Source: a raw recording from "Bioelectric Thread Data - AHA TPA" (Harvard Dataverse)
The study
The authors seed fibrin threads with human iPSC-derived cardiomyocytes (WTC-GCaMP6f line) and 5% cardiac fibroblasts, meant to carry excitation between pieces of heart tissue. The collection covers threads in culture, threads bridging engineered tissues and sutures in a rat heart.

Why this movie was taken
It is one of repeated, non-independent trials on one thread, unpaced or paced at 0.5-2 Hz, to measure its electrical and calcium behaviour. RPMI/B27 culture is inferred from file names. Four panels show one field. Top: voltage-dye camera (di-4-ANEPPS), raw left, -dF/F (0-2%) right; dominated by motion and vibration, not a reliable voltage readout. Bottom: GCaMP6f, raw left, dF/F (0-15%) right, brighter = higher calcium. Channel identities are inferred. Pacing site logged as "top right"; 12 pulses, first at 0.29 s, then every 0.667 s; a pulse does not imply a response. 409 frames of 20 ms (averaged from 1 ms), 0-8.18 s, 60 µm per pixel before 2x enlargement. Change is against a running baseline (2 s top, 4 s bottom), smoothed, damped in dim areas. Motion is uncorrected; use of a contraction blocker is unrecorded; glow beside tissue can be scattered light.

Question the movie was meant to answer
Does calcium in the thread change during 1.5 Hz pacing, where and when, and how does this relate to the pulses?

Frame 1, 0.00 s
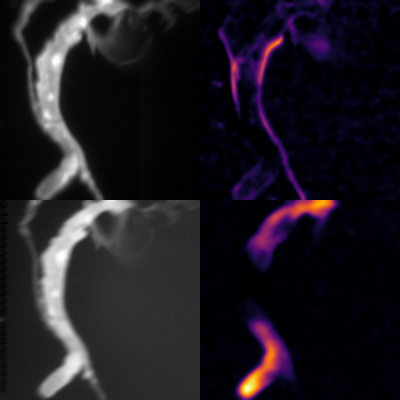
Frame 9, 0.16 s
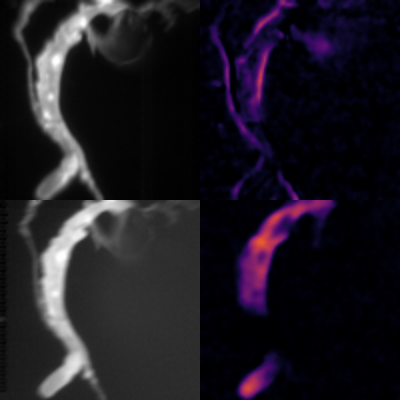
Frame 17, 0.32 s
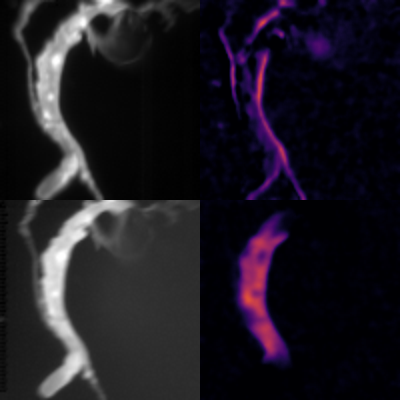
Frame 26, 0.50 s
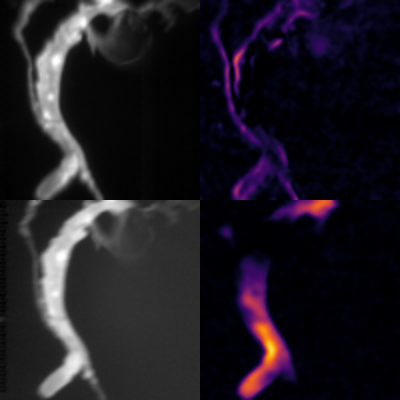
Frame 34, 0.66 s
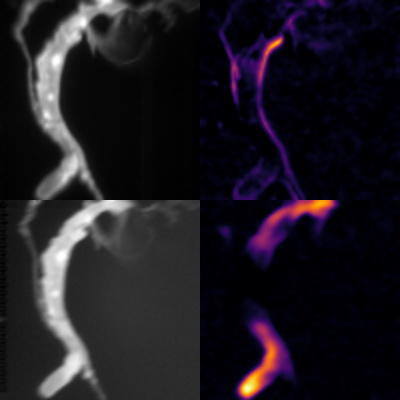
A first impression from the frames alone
The thread conducts so slowly that two successive beats occupy it at once. Seen: a new calcium wave enters the upper arm while the previous one still fills the lower arm (0.00, 0.66, 1.38, 3.33, 4.65, 7.94 s). The notes put the speed near 2 cm/s and the crossing at about 0.71 s, longer than the 0.667 s pacing interval. Established: one cycle then spans roughly speed times period, about 13 mm, so the ends of a centimetre-scale strand belong to different beats. Inference: the thread captures 1:1 but would deliver each beat to tissue at its far end almost a full cycle late, and so short a wavelength could let a small loop sustain re-entry. Weak coupling, low sodium-channel availability, loading by non-myocytes or a winding cell path could each explain the speed.

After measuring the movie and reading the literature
Slow heart-cell thread holds two beats at once
A beat takes about 0.7 seconds to travel the visible part of this lab-grown heart-cell thread, slightly longer than the 0.67 seconds between pacing pulses, so a new beat enters just before the last one has reached the far tip.

A cardiac strand works as a wire only if an impulse crosses it well within one beat. This thread, the only one studied, does not quite manage that at 1.5 Hz. In 11 of 11 beats measurable from end to end in movie 011, the next wave entered before the previous one reached the tip: crossing 0.707 s against a 0.667 s period. The finding against this comes first: the margin is thin. Over a slightly shorter stretch (210 of 246 px) it is 0 of 11 beats. The claim is therefore limited to nearly the whole visible thread.

Each of 12 pulses is followed by a wave entering the field about 0.1 s later. Three onset measures agree within 2 ms over 225 px. Averaging, smoothing and folding cannot have produced it: simulated waves of known speed were recovered within 2 ms, and fast waves gave no overlap. The raw channel was used, so the running baseline is not involved. Motion is 0.03-0.12 px. End-point bias from scatter or the field edge was not tested.

The striking picture of both ends bright lasts 59% of the cycle, but much of that is the 0.41 s calcium transient; two advancing fronts coexist for about 6%.

Other recordings fit. Over the full length the overlap occurs in 10 of 10 beats in 010, 11 of 11 in 012, 12 of 12 at 1.7 Hz in 015, and 0 of 6 in 022, where 1.9 Hz pulses drive every second beat. Crossing lengthens with effective rate, though in 015 it shortens through the train. An unpaced beat in 001 begins mid-thread and spreads slowly both ways. I withdraw a sharply localised delay zone: a second onset method shows thread-wide slowing of about 29-54% per main segment.

Speed is 2.0 cm/s if 60 um is the displayed pixel, 1.0 cm/s if it is the native pixel.

Seen: capture, slow continuous conduction, late tip. Untested: cause, re-entry, and delivery to other tissue. The reader's 13 mm is speed times period, not refractory wavelength.

No source paper was found and the record gives no speed. Nearest is PMC6004416: fibrin microthreads at 3.69 cm/s on day 7. Several simultaneous waves in tissue rings are published and modelled (PMC7031392), as is rate-dependent slowing (PMC13710728). What remains new is only the instance: a paced open thread longer than one conduction cycle. It is an expected result, useful mainly as a caution about such bridges.

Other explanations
1. Overlap is only long calcium decay: partly right. Calcium overlap (59%) far exceeds front overlap (6%) at 1.5 Hz, and at 1.5 Hz fronts overlap only over the full visible length. At 1.7 Hz fronts overlap for 48% of the cycle. As the whole explanation, about 6%.
2. Independent pacemakers giving an apparent phase wave: against it, exact locking at two rates, 2:1 at the 1.9 Hz drive, one beat in 8 s unpaced, bidirectional spread. About 1%.
3. Motion, scatter, averaging or baseline artefact: raw data, motion 0.03-0.12 px, simulation recovers known speeds. Scatter or the field edge could bias the end points by some tens of ms, which matters for the thin 1.5 Hz margin; this was not tested. As a full explanation, about 1%.
4. Wrong scale: 1.0 instead of 2.0 cm/s, about 35% likely; timing unaffected.
5. Calcium onset lagging voltage progressively along the thread: untestable without voltage; similar transient duration at both ends argues against it. About 3%.
6. Weak junctions, low sodium-channel availability, fibroblast load, winding path: none distinguishable.

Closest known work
Nearest: PMC6004416 (opened, passages): human stem-cell cardiomyocytes on fibrin microthreads, calcium-based velocity 3.69 +/- 1.76 cm/s at day 7, 24.26 +/- 8.42 cm/s at day 21. Same construct type and slow early speed; passages read show no rate dependence or overlapping beats.
PMC7031392 (opened, passages): human iPSC cardiomyocyte tissue rings with GCaMP3 carrying 1, 2 and 3 simultaneous travelling waves in 1, 3 and 5 mm rings, modelled by restitution. Same principle; differs in being self-sustained circulation in rings.
PMC13710728 (opened, passages): engineered human heart tissue about 39 cm/s falling to about 21 cm/s at fastest pacing; 1.6 to 0.7 cm/s before wavebreak in a drug-induced long-QT case. Same rate slowing, far faster at baseline.
PMC7841168 (opened, passages): maximum capture rate in human iPSC cardiomyocyte layers; 4-5 Hz captured in controls.
PMC13387363 (opened, passages): engineered tissues paced at 700 ms with velocity and restitution plotted; no threads in passages read.
Left as new: only the instance, a paced open fibrin thread whose visible length exceeds one conduction cycle.

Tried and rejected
- The localised delay zone, weakened by an independent onset method and withdrawn as a main claim.
- Phase-correlation motion tracking gave about 0 px without a control; replaced by least squares with a known shift. It was run on 011, 022 and 001 only.
- Spectral peak for 001 meaningless with one beat; kymograph used.
- Overlap is not monotonic with pulse rate: at 1.9 Hz the thread answers 2:1.
- Steady state does not hold in every train: crossing falls from 0.877 to 0.798 s through 015 and 0.703 to 0.684 s through 010; it is flat in 011. The 1.7 Hz mean therefore includes adaptation.
- The 001 middle segments are not comparable with paced ones, because the beat starts inside them.
- Entry lag plus one whole cycle: lag grows smoothly 0.08, 0.10, 0.12 s with rate, so unlikely (inference).
- Voltage panel not used; movie 003 not opened (limit of five).

